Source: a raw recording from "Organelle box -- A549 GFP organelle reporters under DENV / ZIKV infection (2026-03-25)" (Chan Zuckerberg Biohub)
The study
Live human A549 lung adenocarcinoma cells, each well carrying one GFP-tagged organelle marker, were imaged in 3D every 6 h on a spinning-disk confocal in two uninfected wells, one Dengue-infected well and one Zika-infected well.

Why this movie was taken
It is one field of an uninfected control well (B1), for comparison with infected fields carrying the same marker. It was not chosen for what it shows and may be uneventful. Left panel: GFP-tagged NPM1, a nucleolus marker, as the archive's maximum projection, which may not span the cells' whole depth; gamma 0.7, fixed contrast, brightest parts can saturate. Right panel: label-free phase of the same field, one plane, reconstructed from brightfield. Scale 0.353 µm per pixel. Only 4 frames, at 0, 6, 12 and 18 h after the first; filming began a few hours after virus was added to the infected wells. Cells can move, divide or detach unseen between frames. Bleaching, drift and focus were not corrected. Fields of one well may overlap and are not independent replicates.

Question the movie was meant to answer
Without virus, what do the NPM1 signal, the nuclei and the cells look like over 18 h, and what, if anything, changes?

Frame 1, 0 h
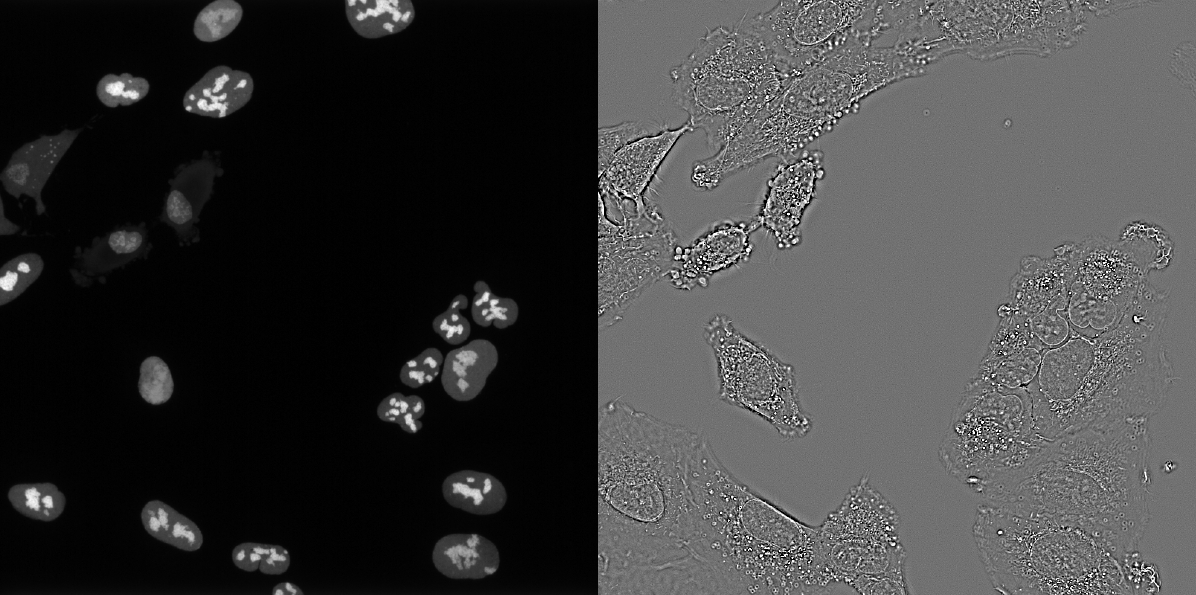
These A549 lung carcinoma cells are adherent epithelial cells growing in patches with bare substrate between them, and their nucleoli are the structures under study. NPM1 is a pentameric RNA-binding protein of the nucleolus's outer granular component, where ribosomal subunits mature (PMC5827731). It exchanges with a nucleoplasmic pool and, in other work, disperses under many stresses (PMC5133708) and in mitosis. Without virus, this well tests how much the nucleoli and cells change on their own over 18 h.

Most cells look to be keeping assembled nucleoli: NPM1 fills several irregular, partly fused bodies, about five times brighter than the nucleoplasm. Several nuclei in the right-hand cluster are lobed or budded, which may reflect the unstable genome of this tumour line.

A minority differ. The isolated cell between the patches holds NPM1 almost evenly, with faint mottling, through its nucleus; nucleolar stress or entry into mitosis could both do this. One nucleus at the upper edge keeps a broad nucleolus, but only about twice as bright as its nucleoplasm. Two contracted, knobbly-edged cells beside the left-hand group are joined by a thin bridge and have small, speckled nuclei plus NPM1 in the cytoplasm, so they are most likely sisters leaving mitosis and re-importing NPM1. A neighbour shows cytoplasmic NPM1 with bright dots, like the nucleolus-derived foci that carry NPM1 into G1 (PMC3347620).

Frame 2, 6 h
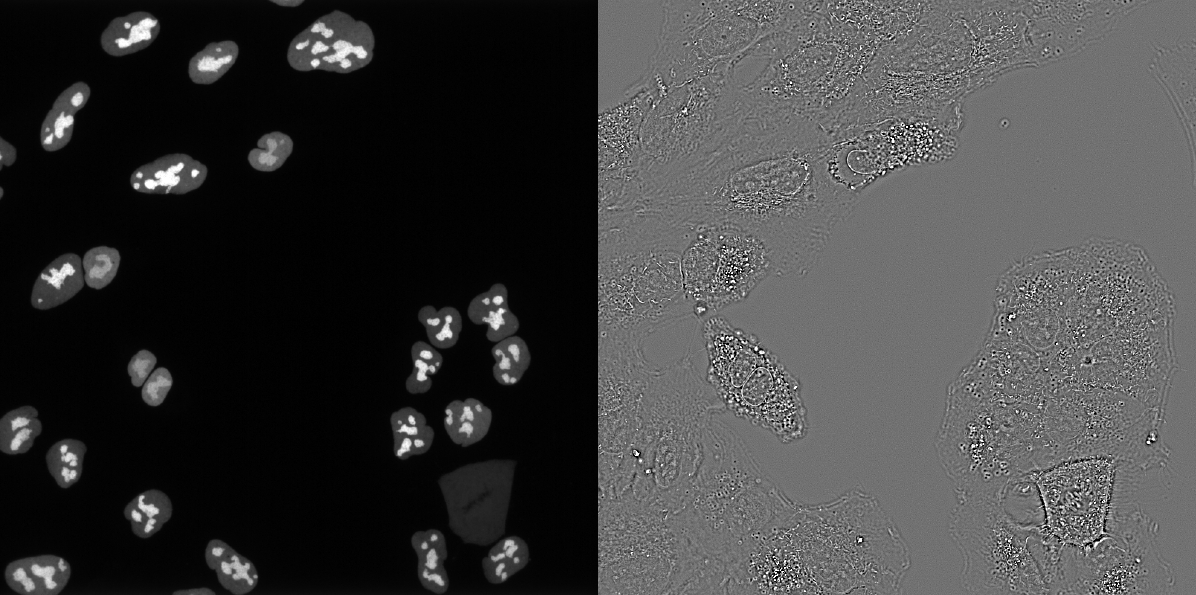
At least part of this population is cycling, and its nucleoli come apart and rebuild with division. In the lower right cluster, a contracted polygonal cell has NPM1 spread evenly through its cytoplasm, interrupted by a dark bar. This is most likely a metaphase plate, where packed chromosomes exclude NPM1. The cluster has gone from seven nuclei to eight plus this cell. Its large nucleus of about 300 µm² is gone and smaller ones of about 170 and 210 µm² lie near its place, consistent with an unseen division.

The bridged, knobbly pair has probably finished leaving mitosis. Two cells near its former position, probably the same sisters, now hold NPM1 in larger nuclei of about 160 µm² with pale, merged nucleoli and no obvious cytoplasmic signal, as expected once NPM1 has been re-imported.

The isolated cell's even NPM1 has given way to two small, abutting nuclei of about 90 and 110 µm², each with nucleolar patches. Mitosis now explains its earlier state better than stress, although its outline still looks like one cell, so cytokinesis is uncertain. The pale upper-edge nucleus is probably the one that now carries a bright, compact nucleolus, so weak NPM1 concentration can be reversible. The patches have spread, cutting the bare substrate from about 40% to 30% of the field.

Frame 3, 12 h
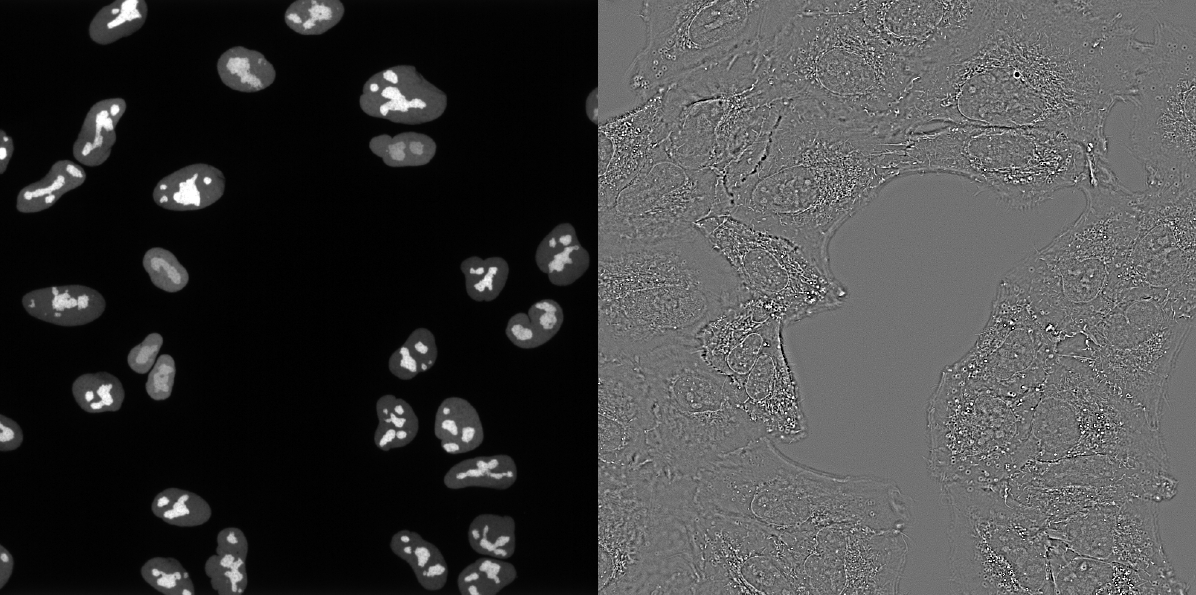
Some cells have completed division, and the patches have closed up much of the open substrate, roughly from 30% to 14% of the field, while keeping assembled nucleoli. In the right-hand cluster the metaphase-like cell is gone and about ten nuclei stand where there were eight plus that cell. This fits its completing mitosis and rebuilding nucleoli in both daughters, though which two they are is unclear. Upper-patch cells have flattened and moved to meet the right-hand cells, nearly enclosing the remaining gap.

The formerly isolated cell has joined its neighbours, but its two nuclei, now about 115 and 130 µm², still abut within what looks like one outline. It may be binucleate, or two sisters pressed together with a boundary too fine to see.

Four nuclei, these two included, still have pale nucleoli only two to two and a half times brighter than their nucleoplasm, against about sixfold in a typical nucleus. Their nucleoplasm is at least as bright as in typical nuclei, so low tagged-NPM1 expression alone would not explain them; weaker NPM1 retention in the nucleolus is more likely. Recent mitosis alone explains this less well after another 6 h. In one tracked upper-left nucleus, the main nucleolus has become more compact, probably by fusion.

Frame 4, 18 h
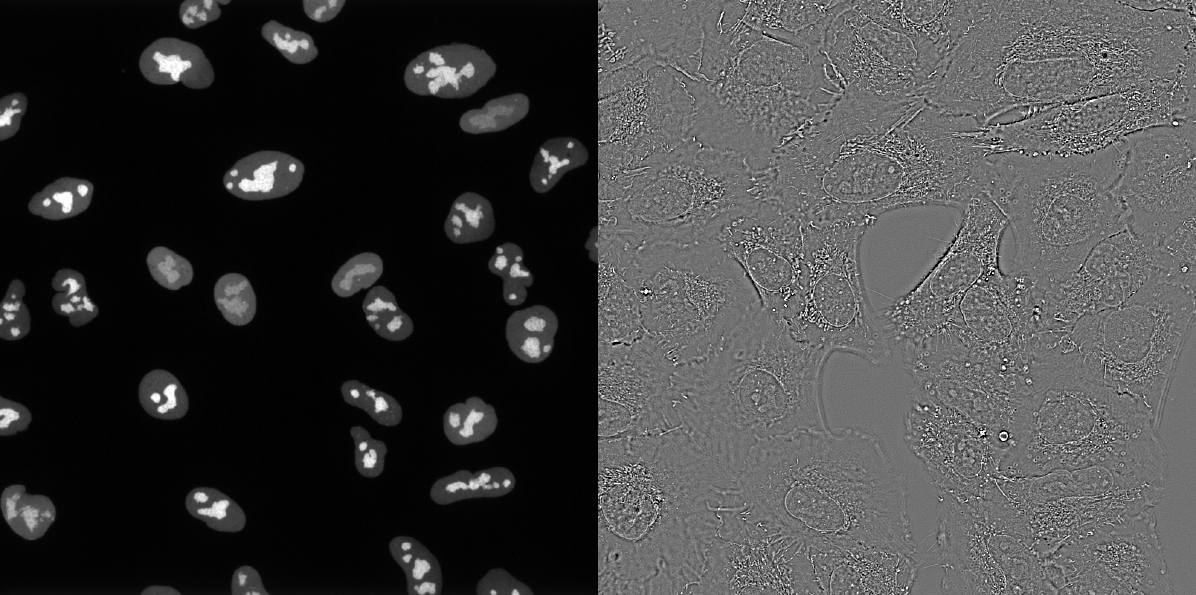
The cells are closing the bare substrate by spreading and migrating while their nucleoli persist. A narrow cell now spans the central gap, leaving only small openings, about 4% of the field. One recognisable nucleus has travelled roughly 26 µm toward the gap yet keeps a large nucleolus with three small satellites, so this layout can last hours in a moving cell.

Pale nucleoli also persist, again in four nuclei. The pale nucleus beside the largest upper nucleus stays pale as the two shift together, while its neighbour remains bright. This favours a lasting cell-to-cell difference over recent mitosis or bleaching. Because the pale nuclei keep a nucleoplasmic signal as strong as or stronger than that of typical nuclei, the difference is more likely in nucleolar retention of NPM1 than in a low level of the tagged protein.

The abutting pair is gone, and three single pale nuclei lie around the gap. One matches the nearby pale cell, which has hardly moved. The other two, about 44 µm apart and 195 to 215 µm² in area, are probably the pair's members, now separate and enlarged. That fits late-separating sisters better than a stable binucleate cell, though identities are uncertain across six hours.

No clear mitotic cell or widespread nucleolar dispersal is visible.

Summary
The nucleolus is a ribosome-making condensate, built around active rRNA genes and dismantled at mitosis. NPM1 exchanges between its outer granular component and the nucleoplasm. At 0 h most of these A549 cells held NPM1 in several bright nucleoli. An isolated cell had it nearly even through the nucleus, an upper-edge nucleus had a broad pale nucleolus, and a contracted, bridged pair, probably sisters leaving mitosis, had some in the cytoplasm.

By 6 h the pair's probable successors had only nuclear NPM1, and the isolated cell had two abutting nuclei. One metaphase-like cell held NPM1 throughout its cytoplasm, excluded from a central bar; it was gone by 12 h, when every visible nucleus had nucleoli.

Visible nuclei rose from about 20 to 27 (counting the metaphase-like cell), 30 and 32, including partial ones at the edges. Division and cells entering the field both could contribute. The cells spread and migrated, so bare substrate fell from about 40% of the field to 30%, 14% and 4%. The abutting nuclei had probably separated by 18 h, arguing against a stable binucleate cell.

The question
Partly answered. Without virus, most interphase cells keep bright, irregular nucleoli in all four frames, while individual nucleoli rearrange or fuse. The main population changes are more nuclei and closure of bare substrate, with no progressive nucleolar loss or widespread death visible. Even or cytoplasmic NPM1 is seen only at 0 and 6 h here, but three other uninfected fields show cytoplasmic NPM1, often in sister-like pairs, at later times too, so this timing is probably chance. A pale minority persists from 6 to 18 h. Dispersed, cytoplasmic or dim NPM1 in a few cells is therefore not, alone, evidence of infection. Six-hour gaps hide the divisions and make identities uncertain, and one field cannot give the well's normal rates or test a viral effect.

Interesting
1. Four pale nuclei appear at 6, 12 and 18 h, probably two sister pairs from the unusual 0 h cells. Their nucleoli are only about twice as bright as a nucleoplasm that is itself as bright as or brighter than usual. That argues against simply low tagged-NPM1 expression and for weaker nucleolar retention, perhaps inherited or from shared stress, though a projection cannot correct for nuclear thickness. Persistence is fairly likely, ancestry less so. Ten-minute tracking, endogenous NPM1 staining, FRAP and nascent-rRNA labelling would test this.

2. The isolated cell's even NPM1 at 0 h preceded two nuclei, while its outline was still spread. It may have been in prophase, when NPM1 leaves the nucleolus for the nucleus at large (PMC3347620), but prophase is brief and reversible stress or incomplete nucleolar rebuilding remain possible. Confidence is low. Faster imaging with DNA and cell-cycle reporters would decide.

3. The metaphase-like cell stayed polygonal among its neighbours rather than rounding fully, and another field of this well has an elongated metaphase-like cell at 12 h. Retained adhesion or crowding could hold such shapes, perhaps influencing spindle orientation. The shape is clear, the cause a guess. Imaging DNA, actin and adhesions in sparse and crowded cells, with adhesion perturbation, would test it.

